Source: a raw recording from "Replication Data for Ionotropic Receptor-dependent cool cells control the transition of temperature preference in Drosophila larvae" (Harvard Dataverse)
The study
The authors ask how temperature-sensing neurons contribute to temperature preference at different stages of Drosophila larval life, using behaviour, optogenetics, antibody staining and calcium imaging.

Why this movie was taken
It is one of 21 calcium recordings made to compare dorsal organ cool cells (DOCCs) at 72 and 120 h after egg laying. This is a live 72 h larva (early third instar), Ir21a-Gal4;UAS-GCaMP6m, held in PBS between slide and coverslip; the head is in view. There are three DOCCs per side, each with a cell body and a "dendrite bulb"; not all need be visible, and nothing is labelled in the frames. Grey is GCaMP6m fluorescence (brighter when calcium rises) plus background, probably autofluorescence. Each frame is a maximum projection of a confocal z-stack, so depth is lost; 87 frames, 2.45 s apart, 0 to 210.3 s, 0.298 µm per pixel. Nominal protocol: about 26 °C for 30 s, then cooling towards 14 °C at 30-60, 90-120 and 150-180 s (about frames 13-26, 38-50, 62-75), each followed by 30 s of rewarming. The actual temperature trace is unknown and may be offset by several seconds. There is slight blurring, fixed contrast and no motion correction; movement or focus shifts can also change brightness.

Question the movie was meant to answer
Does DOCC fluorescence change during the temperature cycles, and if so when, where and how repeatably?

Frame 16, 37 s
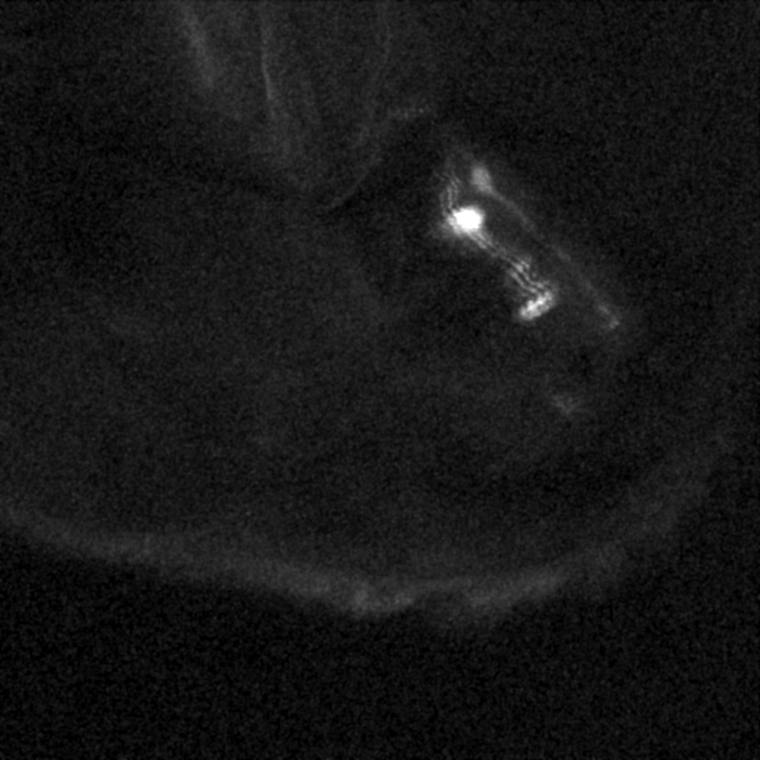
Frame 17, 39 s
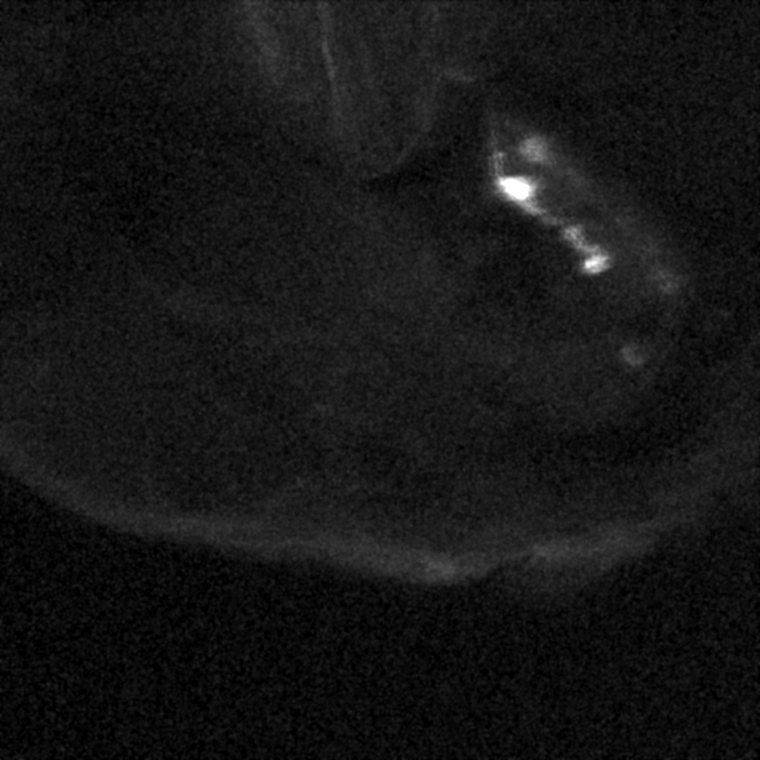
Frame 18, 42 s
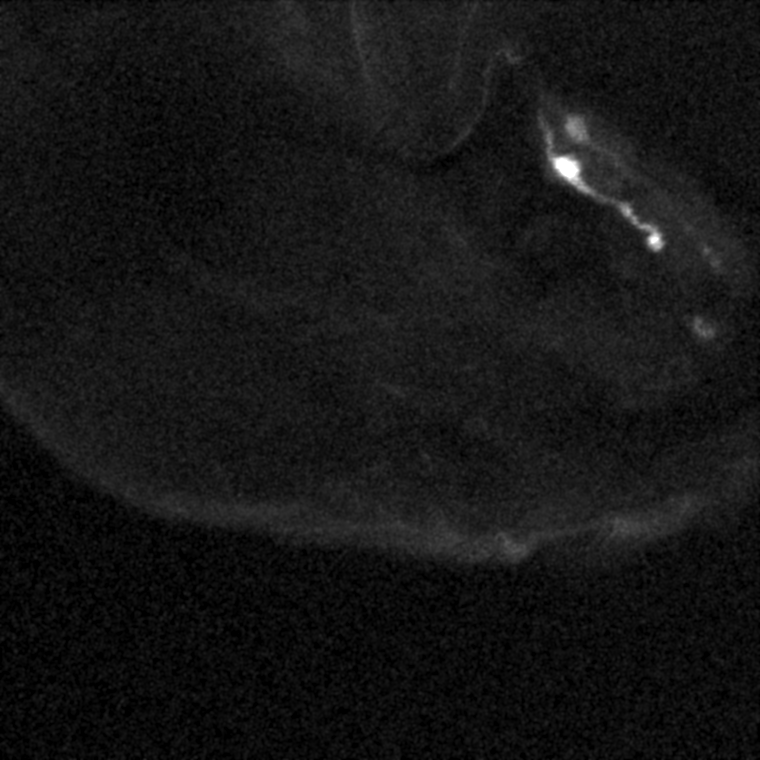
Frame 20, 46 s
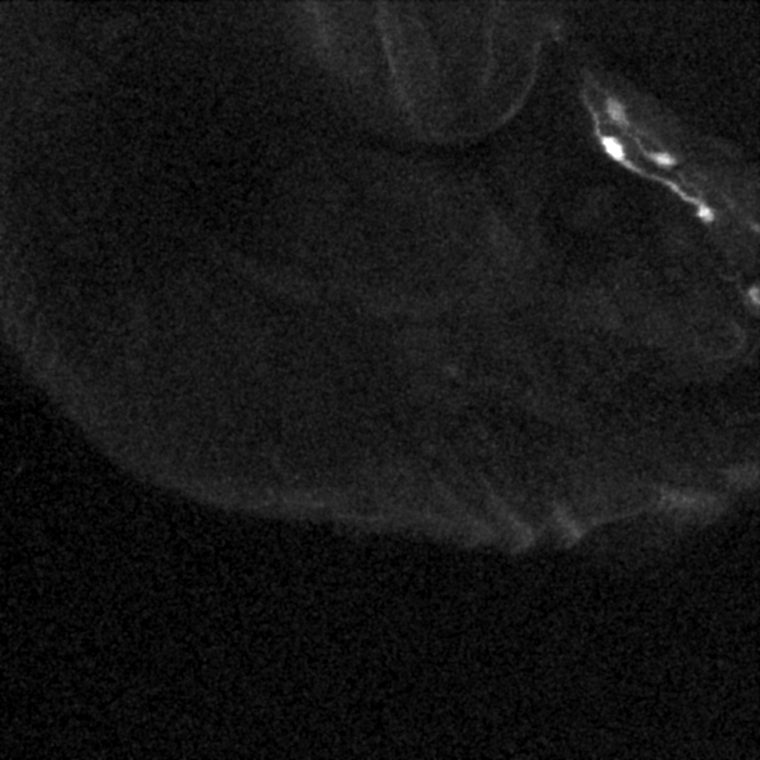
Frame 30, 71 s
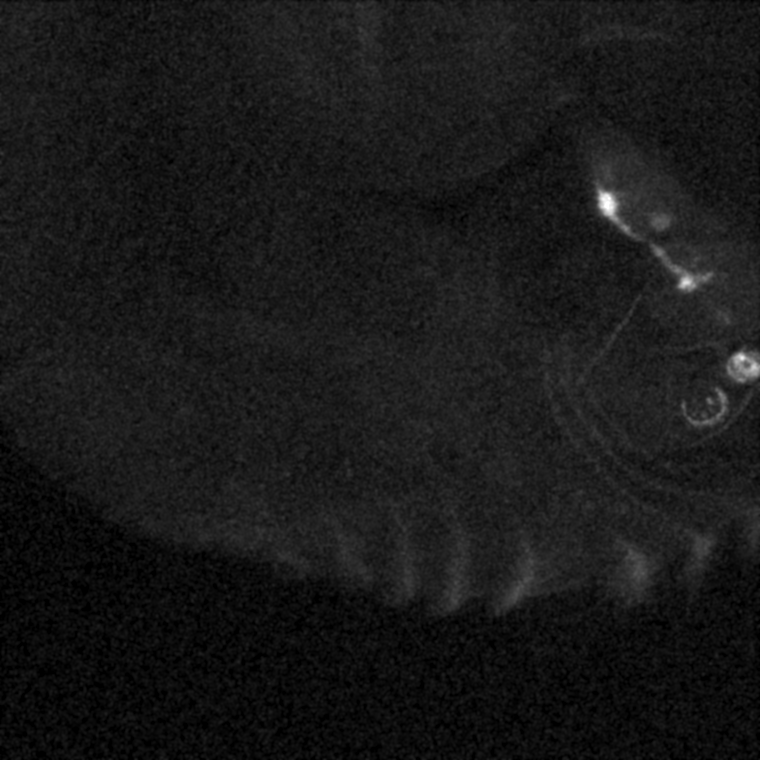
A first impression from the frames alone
The cool cells' active window shrinks each cycle, mainly because onset slips later while switch-off keeps its timing. Seen: the first soma rises at about 32, 98 and 161 s, and leaves saturation at about 71, 130 and 187 s. Its bright phase therefore shortens from roughly 39 to 32 to 26 s. The third soma does the same: it rises at about 45, 108 and 171 s and clearly declines at about 68, 125 and 185 s. The cuticle gives a rough internal clock, because its depth shift recurs with the protocol. The dome dims at about 32, 93 and 152 s, and the surface folds return at about 65, 124 and 181 s, so the intervals are 57-61 s. Against that clock, first-cell onset slips from about 0 to 5 to 9 s, while switch-off stays about 5-6 s after the folds return. Inference: a slipping onset with a fixed switch-off suggests a change in the neuron's starting state. Adaptation or hyperpolarisation left by the previous warming could do this, as could each later ramp starting from a warmer temperature. The notes list the growing lags but attribute them mostly to temperature timing, and do not compare onset with switch-off.

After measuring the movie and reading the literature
Cool cells switch on later each cooling cycle
In all four young larvae examined, the cool-sensing cells stayed lit for a shorter time in each cooling cycle and switched on later; a warmer start to the later coolings is the likeliest reason, but no temperature record was available to test it.

No temperature log was available, so the cause below is inferred, not shown.

The fly larva's cool cells raise their calcium when the head is chilled and lose it on rewarming. The first reader noticed that in this animal the active period shortens over three cycles, mostly because the cells start later. Measurement confirms it: the brightest soma is on from 30.1 to 74.3, 98.9 to 131.9 and 162.5 to 188.9 s, so its active time falls from 44 to 33 to 26 s. Against a 60 s cycle, onset is 9 then 12 s late and switch-off 2 then 5 s early. Cycle-normalised half-maxima of a second soma and the bulb area agree; the third soma slips much less.

The active time shortens in 4 of 4 measured 72 h larvae and in the one 120 h larva measured, noisily; a second 120 h movie was not timed. Onset is the larger part in 3 of the 4 young larvae; in 1453, whose trace has gaps, earlier switch-off contributes more.

What changes may be what the cell meets at the start of each ramp. Before the first cooling the main soma glows at about 40 units; before the second and third at about 17 and 15. Three of four 72 h larvae show such a drop; 1544 does not, yet it slips too. Lower trough, later start, earlier end and lower peak are together what a slightly warmer preparation would give. A toy fixed-threshold cell reading a lagged temperature fits within 1.6 s if rewarming overshoots, and 4.6 s if not, but its best target lies at the edge of the grid and no adaptation model was tried. A later paper with a very similar protocol began at room temperature and rewarmed to 26-28 C. The source itself states 26 C at both ends, which counts against this.

I put the stimulus at about 60%. Adaptation or inhibition left by warming, about 25%, is not excluded: the first-to-third soma delay falls from 14.7 to about 8 s, and the first ramp differs from the rest in both history and possibly temperature. Bleaching would also lower peaks and baselines, but cannot delay a one-frame rise by 9 s. Late switching is unlikely: background steps in the steadiest movie recur about every 60 s, though those in 1544 are irregular.

Could the imaging have made it? Maximum projection and focus shifts alter brightness, and clipping hides amplitude. Neither readily delays onset by similar amounts in several larvae, while the somata stay sharp here; fixed thresholds may exaggerate earlier switch-off. Frames are not averaged.

The nearest paper opened, PMC9701816, times onset and offset in the first cycle only. The source compares amplitudes; its Fig 3C may show the narrowing but could not be seen. The practical point is that, in these larvae, cycle 1 is not a replicate of cycles 2 and 3.

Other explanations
A. Sensory adaptation or after-inhibition left by warming (about 25% as main cause). For: the soma 1 to soma 3 delay falls from 14.7 to about 8 s, so the shift is not common to the cells; 1544 slips without a lower starting level. Against: nothing decisive; cycle 1 alone follows a steady hold, so history and starting temperature are confounded in all five measured movies. No test was possible.
B. Bleaching or indicator loss at fixed thresholds (about 8%). For: lower peaks and lower baselines are also what bleaching predicts, and ganglion autofluorescence (flat, about 8.5 to 8) does not measure GCaMP bleaching. Against: in the main movie soma 1 rises within one or two frames, so scaling cannot delay onset 9-12 s, and half-maximum times agree for three structures. In 1544 rises take about 10 s, so thresholds matter more there. It may contribute to earlier switch-off.
C. Focus, movement or projection (about 5%). Depth and position shift at each switch. Somata are sharp at onset in cycles 2 and 3, but the first dome dimming coincides with movement.
D. Cooler switched progressively later (about 2%). Background steps in the steady 1328 fall at 28.6, 87.7, 148.2 and rise at 59.3, 117.7, 179.0 s. Against this clean picture: in 1544 the background falls at 31.1, 96.3, 150.4 s, irregularly, and against that clock its cycle-2 slip nearly vanishes (lag 7.3, 8.4, 17.0 s).

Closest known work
Nearest: PMC9701816 (opened in passages), a 2022 DOCC GCaMP6m study with three cooling/rewarming cycles on what appears to be the same rig. It times activation from cooling start and deactivation from warming start, in the first cycle only. What is left as new is only the cycle-to-cycle comparison of onset and switch-off. PMC8055001 (opened): same recordings, amplitude only. PMC11459462 (opened in passages): two A-type and one B-type cool cell with distinct calcium dynamics, relevant to the differing somata; no per-cycle shift in the passages read. PMC4851551: DOCCs rise on cooling and fall on warming under sinusoidal stimulation; no cycle drift in the passages read. PMC10641456: DOCC sensitivity across stages; nothing on cycle-by-cycle timing in the passages read.

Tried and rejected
First soma tracking used a wrong start point and was discarded. Tracking in 1355 first lost the organ and was redone. Mean background and sharpness as a thermometer: clear steps only in 1328; irregular in 1544 and motion-dominated elsewhere. Dome brightness as proof of overshoot: higher after rewarming than at the start, but the head moved, so not used. Dome return time: the dome is off-field in part of cycles 1 and 2. Dendrite trace of 1328 was too weak. A search for a paper on opponent larval thermosensors returned nothing relevant; history-dependent threshold searches gave no larval cool-cell match. Not done: half-maximum timing in the other 72 h movies, third-soma timing in them, timing in 1524, an adaptation model, and the 15 or so recordings not opened.

